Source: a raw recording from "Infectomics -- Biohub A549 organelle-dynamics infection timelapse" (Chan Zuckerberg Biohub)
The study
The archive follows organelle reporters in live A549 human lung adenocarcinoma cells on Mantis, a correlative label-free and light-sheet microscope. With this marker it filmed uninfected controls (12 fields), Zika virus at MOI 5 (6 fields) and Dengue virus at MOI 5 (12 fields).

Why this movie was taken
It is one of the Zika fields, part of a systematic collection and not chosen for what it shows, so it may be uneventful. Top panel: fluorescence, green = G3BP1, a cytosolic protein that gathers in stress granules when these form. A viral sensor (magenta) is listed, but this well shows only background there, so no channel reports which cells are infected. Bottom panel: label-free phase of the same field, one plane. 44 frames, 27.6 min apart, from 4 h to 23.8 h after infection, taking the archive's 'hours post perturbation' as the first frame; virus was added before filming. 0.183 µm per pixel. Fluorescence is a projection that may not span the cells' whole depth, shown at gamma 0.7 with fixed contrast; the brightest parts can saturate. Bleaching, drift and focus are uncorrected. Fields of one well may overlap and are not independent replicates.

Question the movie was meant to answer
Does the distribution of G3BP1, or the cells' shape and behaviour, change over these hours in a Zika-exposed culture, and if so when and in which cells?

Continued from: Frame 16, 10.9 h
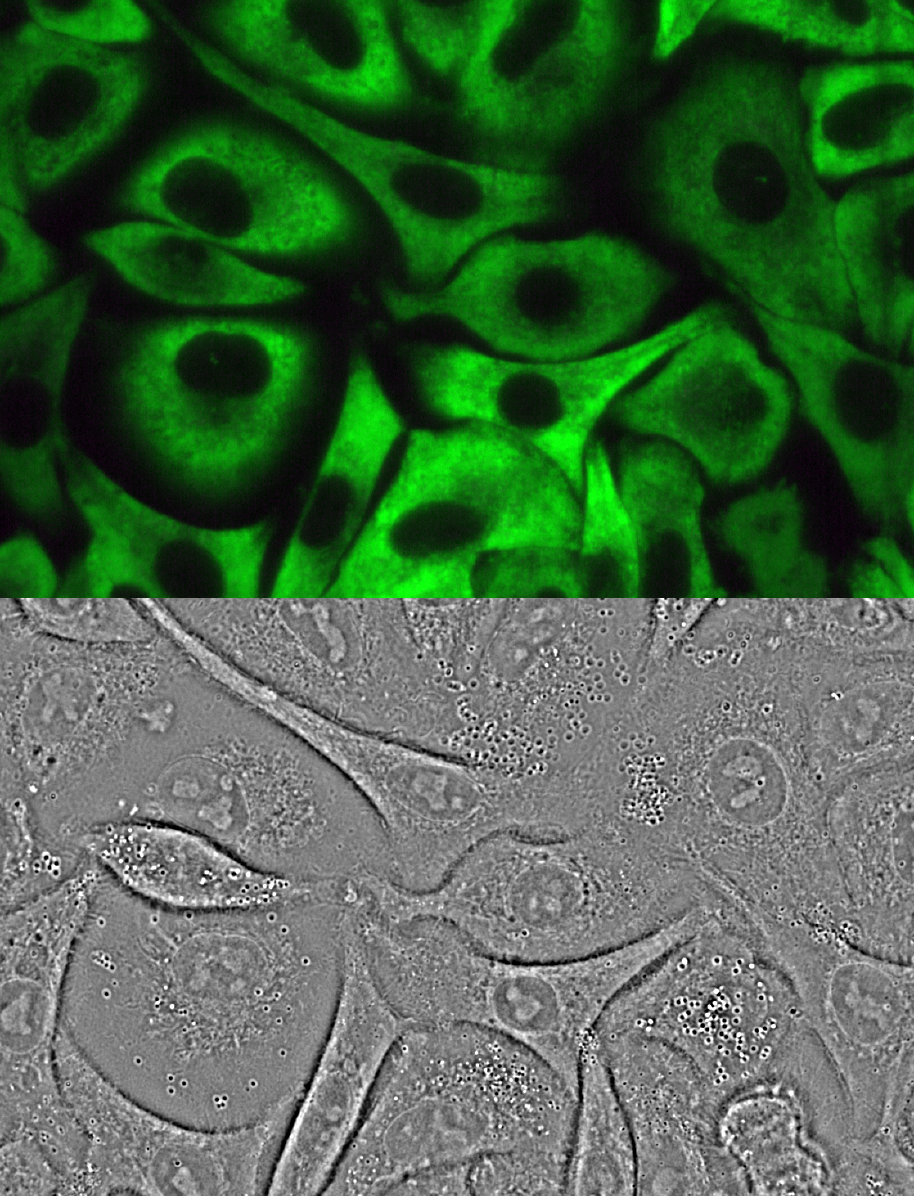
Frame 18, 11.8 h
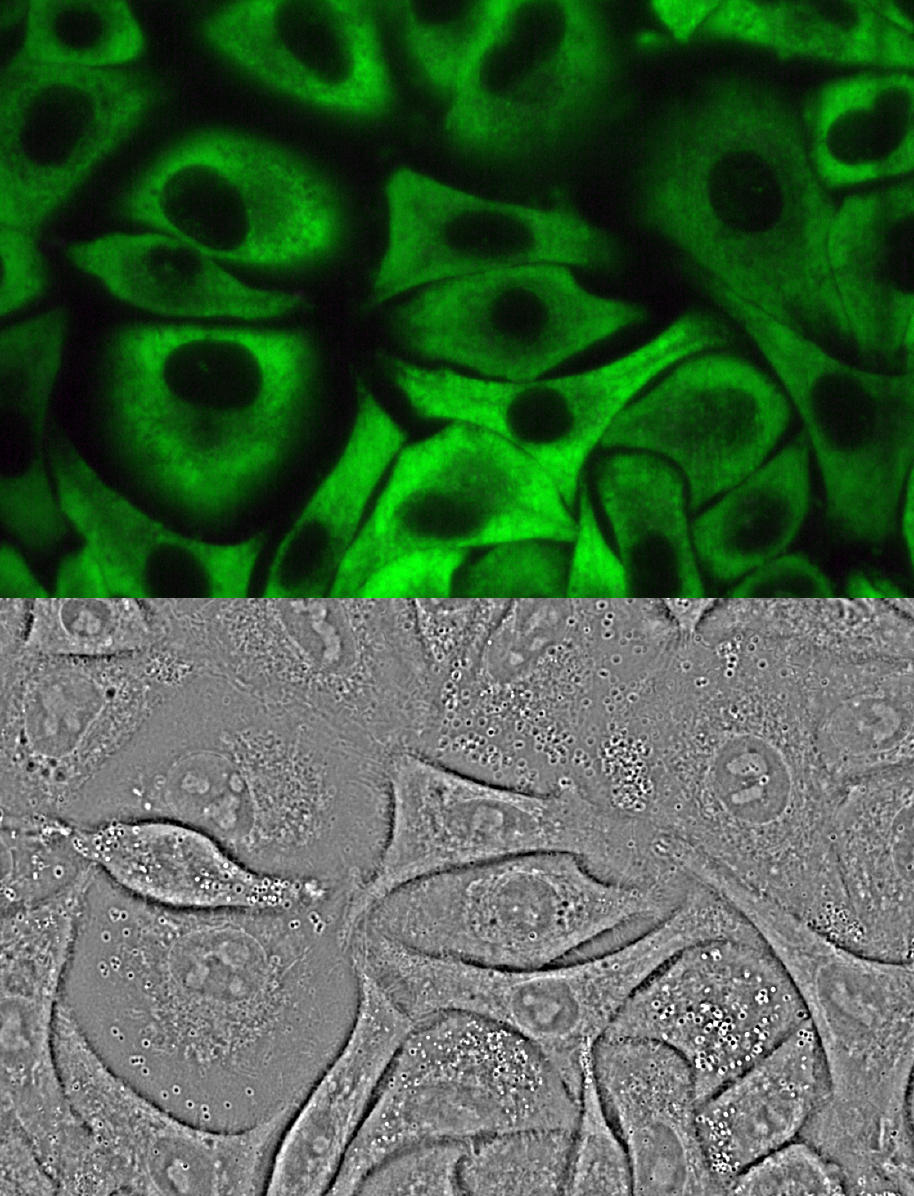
The rounded lower-right cell was dividing, not dying: by 11.4 h two daughters are flattening beside the droplet-rich cell, and by 11.8 h each has a G3BP1-poor centre, consistent with a reformed nucleus. One has become a flat polygon with straight borders against its neighbours. Its many droplets show that the parent only looked droplet-poor, probably because phase samples one plane.

The upper spindle-shaped cell withdraws its very long tail. Much of it is gone by 11.4 h, leaving a blunt tip with a thin strand ahead, and by 11.8 h the cell is a compact trapezoid. This fits rear-adhesion release and actomyosin contraction, with a retraction fibre briefly left behind. Below it, the central cell's tethered neck first shortens to a knob, then merges into a lens-shaped body as the opposite end extends.

The bright lower cell's nucleus looks hazier, perhaps from overlying cytoplasm, focus or approaching mitosis. G3BP1 stays diffuse, with no visible cytoplasmic granules at 11.8 h.

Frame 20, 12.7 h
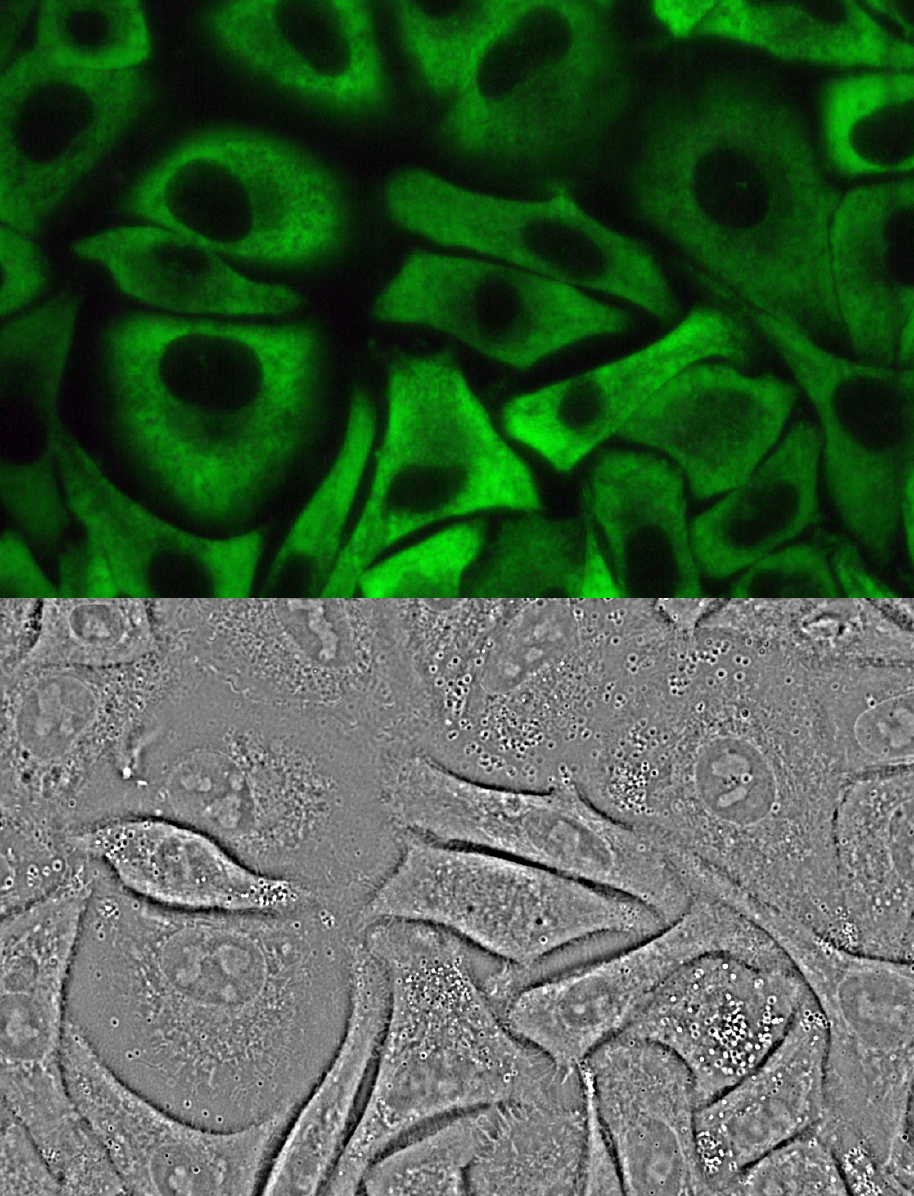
The bright branched cell has given up one of its three arms, and the bright, droplet-containing cell below has taken the space. The lower cell moves first: by 12.3 h its front has pushed up against the arm, which is thinned but still stretched along the central cell. By 12.7 h the arm is gone and its owner ends in a blunt edge near the nucleus, consistent with adhesion release and actomyosin recoil. As with the triangular cell's earlier retraction, crowding by a neighbour may have triggered this. The lower cell's droplets spread into its new front while its nucleus stays at the rear.

That nucleus now excludes G3BP1 more sharply, so its earlier haziness was probably overlying cytoplasm or focus, not approaching mitosis. The trapezoid cell withdraws its lower tip and shifts its nucleus toward its extending opposite end, and the central cell becomes angular.

G3BP1 refills these shapes evenly, with no visible granules at 12.7 h.

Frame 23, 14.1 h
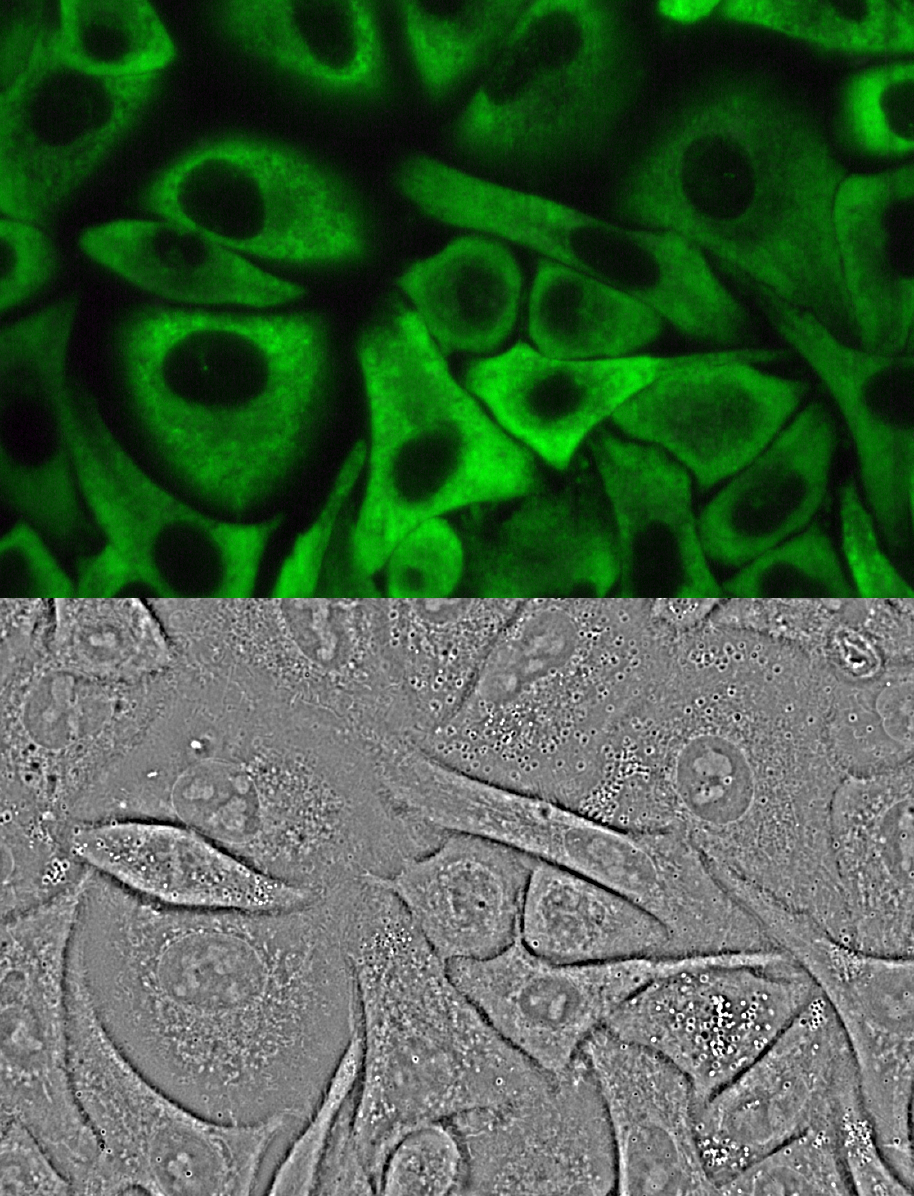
The central cell has divided, and its daughters are already re-entering interphase. At 12.7 h it is angular with a sharp, G3BP1-excluding nucleus. By 13.2 h it is a sphere with G3BP1 throughout, consistent with nuclear envelope breakdown, and fine fibres radiate from it in phase. The small G3BP1 specks near its former end are probably membrane left by retraction. By 13.7 h there are two separate daughters, and by 14.1 h both are broader and flatter around G3BP1-poor centres, as expected when nuclei reform. The bright cell at the lower edge rounds up by 13.7 h and is small with a G3BP1-poor centre by 14.1 h. It probably divided too, with its sister outside the field.

The bright branched cell pushes toward the lower droplet-containing cell, closing the gap as its opposite arm narrows to a thin tail.

Cycling therefore continues past 13 h in this exposed culture, though these cells' infection status is unknown. G3BP1 stays diffuse, without visible cytoplasmic granules.

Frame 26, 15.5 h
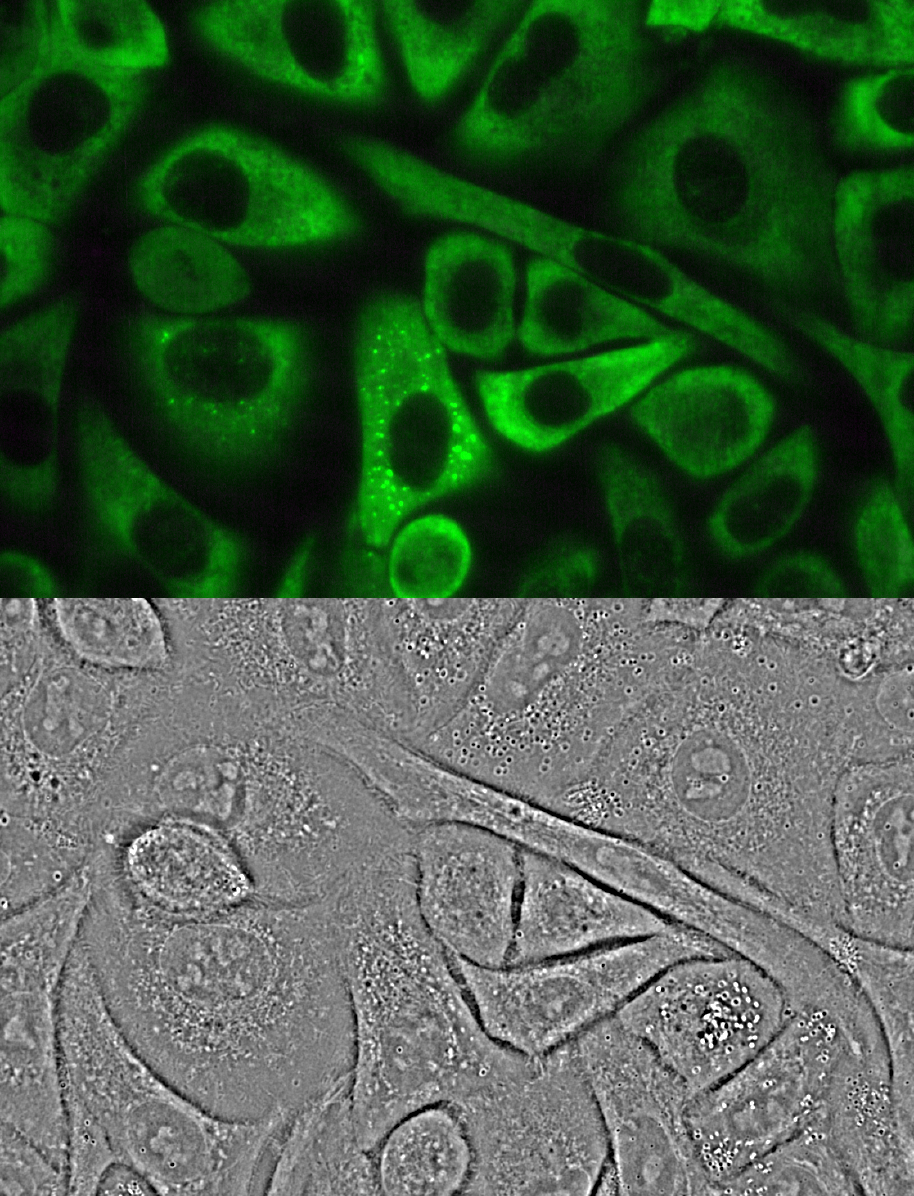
G3BP1 has condensed for the first time, in two cells. The bright lower cell that had taken the branched cell's space is diffuse at 14.1 h but full of round cytoplasmic granules by 14.6 h. These look coarser near the nucleus by 15.1 h and persist at 15.5 h. The large flat cell below the fusiform cell follows, with faint puncta at 14.6 h and distinct ones by 15.1 h. They look fewer and dimmer at 15.5 h, but a focus change may contribute.

The abrupt, persistent condensation fits stress granules forming as translation initiation stalls. Staggered onset beside diffuse neighbours argues for cell-intrinsic stress rather than a uniform shock, and the similarly bright branched cell's diffuse signal argues against expression level alone. PKR sensing viral RNA is plausible, but infection remains unproven. Neither cell rounds up.

The fusiform cell rounds up between 15.1 and 15.5 h as its nuclear exclusion fades, probably entering mitosis, while the branched cell withdraws its tail.

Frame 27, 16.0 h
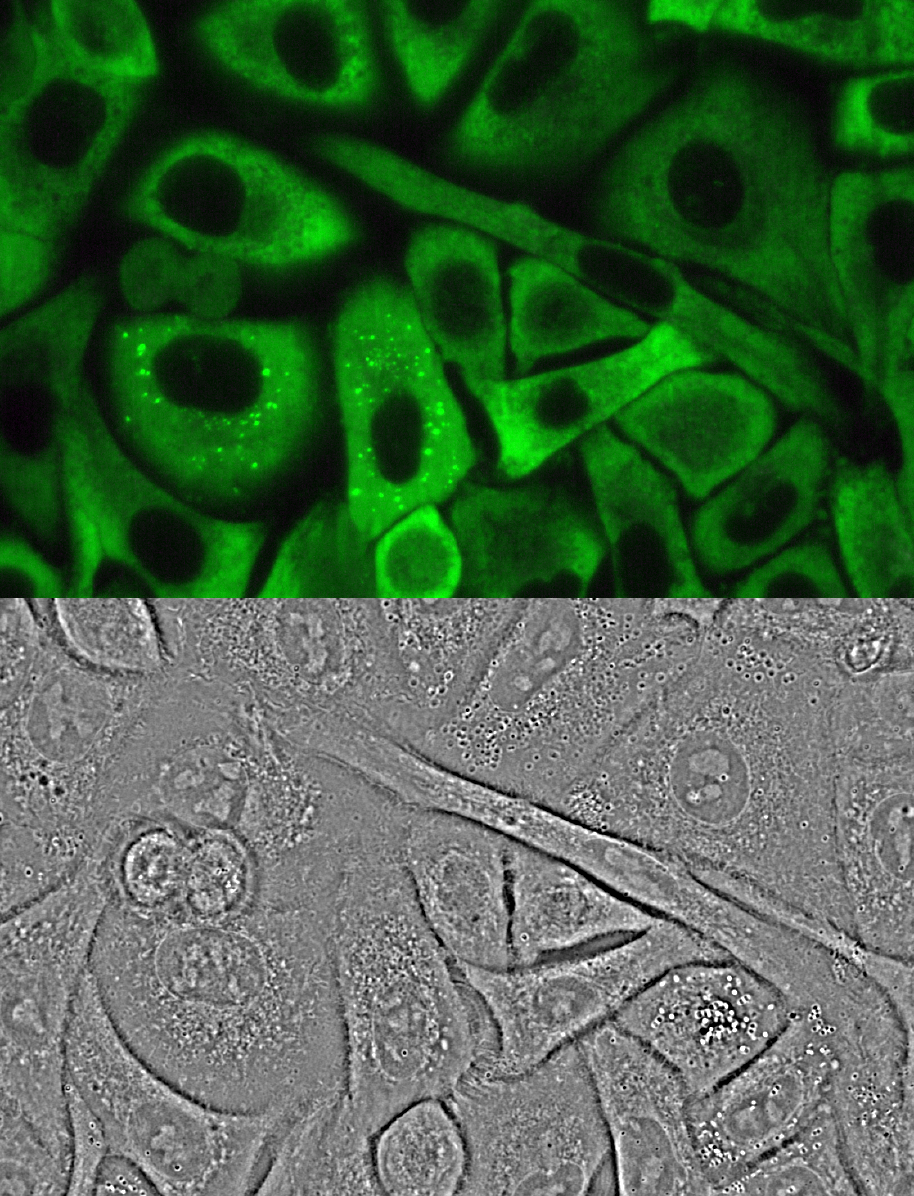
The granule response is persisting in the same two cells, with no visible spread to their neighbours. The large flat cell holds distinct round G3BP1 granules around its nucleus at 16.0 h, so their apparent dimming at 15.5 h was probably focus rather than dissolution. Its diffuse cytoplasm and thin margins also brighten now, so real granule growth cannot be separated from a better-placed plane. The bright lower cell keeps many granules, including a cluster of fine ones above its nucleus. Both cells retain much diffuse G3BP1, so only part of the pool is condensed, and both stay spread with intact nuclei.

The fusiform cell has divided, confirming mitosis: two rounded daughters, still touching across a narrow waist, contain diffuse G3BP1 beside the granule-bearing flat cell. This again points to stress within individual cells, though in other work mitotic cells often resist granule assembly.

The bright branched cell widens its lower end toward the granule-bearing neighbour, with a ruffled edge in phase, while its G3BP1 remains diffuse.

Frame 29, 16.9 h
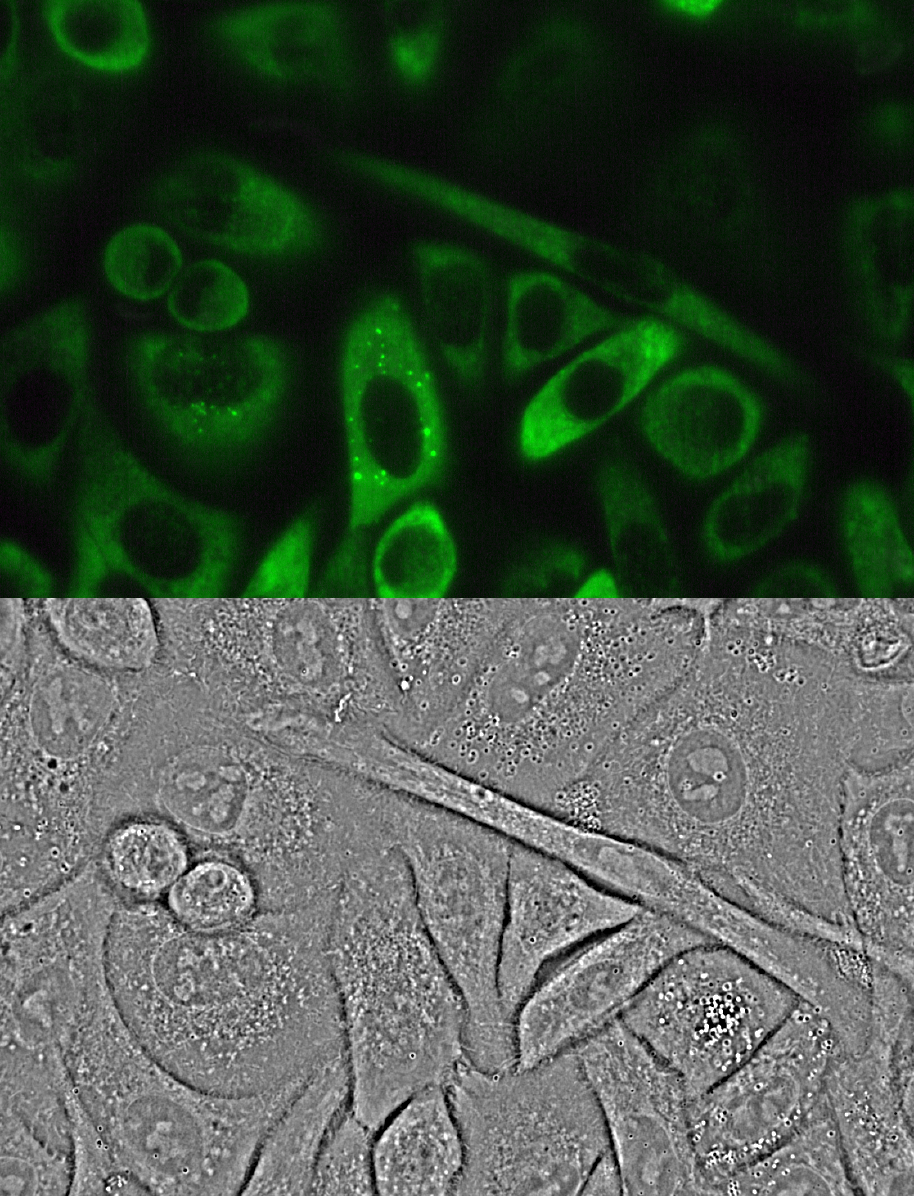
The stress granules persist in the same two cells, without visible recruitment of neighbours. The bright lower cell still has many at 16.4 h and distinct ones around its nucleus at 16.9 h. Fewer are visible then, but the fluorescence plane appears to have moved upward: thin cells fade while rounded cells sharpen and phase shows the flat cells intact. The loss therefore cannot be read as granule disassembly or falling G3BP1. The large flat cell's remaining puncta, now over its nucleus, probably lie in its upper cytoplasm.

The fusiform cell's daughters lose their broad waist by 16.4 h and rebuild G3BP1-poor nuclei, yet remain rounded at 16.9 h, so nuclear reformation precedes respreading.

The bright branched cell reverses its earlier advance, dropping one corner by 16.4 h and becoming lens-shaped, consistent with adhesion release and contraction. One daughter of the central cell extends a tongue into the vacated gap. Both keep diffuse G3BP1 beside the granule-bearing cell, again arguing for cell-by-cell stress.

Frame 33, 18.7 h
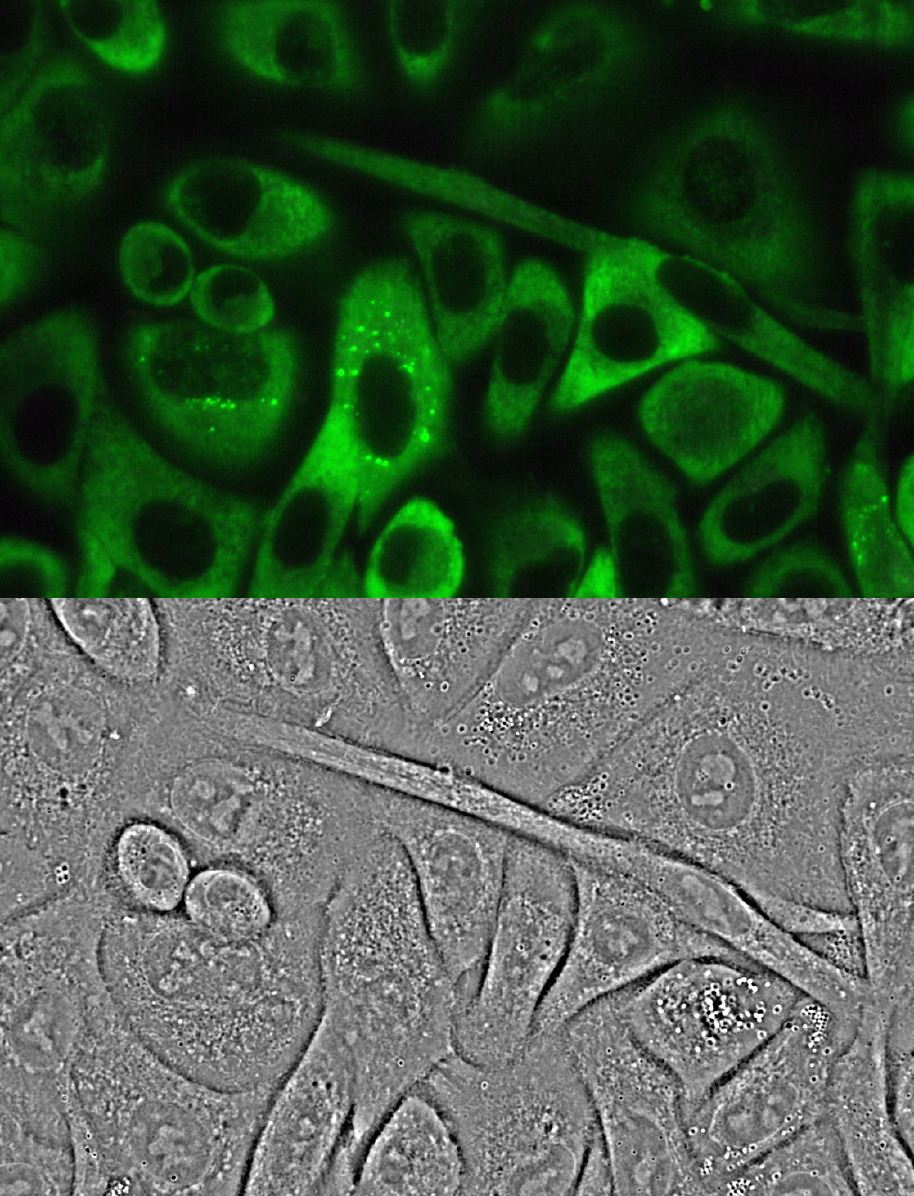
The stress response persists in the first two cells and may now be reaching a third. At 18.7 h a cell at the lower right edge shows small bright G3BP1 puncta where it was diffuse at 16.9 h; later frames must show whether they last. The bright lower cell and the large flat cell recover abundant perinuclear granules at 17.8 h, just as thin cells reappear, so their earlier loss was indeed mostly focus. Four hours of visible granules suggest sustained translational stress, probably through eIF2α phosphorylation, although individual granules may turn over.

A bright cell from the lower edge presses against the granule-bearing cell by 18.3 h yet stays diffuse, so contact is not enough to spread the response. The branched cell re-expands into a triangle, while its neighbour narrows into a spindle.

The fusiform cell's daughters have nuclei but remain rounded more than two hours after dividing, unlike the daughters that respread earlier in the movie. The small bright cell at the lower edge, probably a daughter from about 14.1 h, has stayed compact even longer, so slow respreading is not confined to the pair above the flat cell. Crowding or impaired adhesion could explain both; infection is unproven.

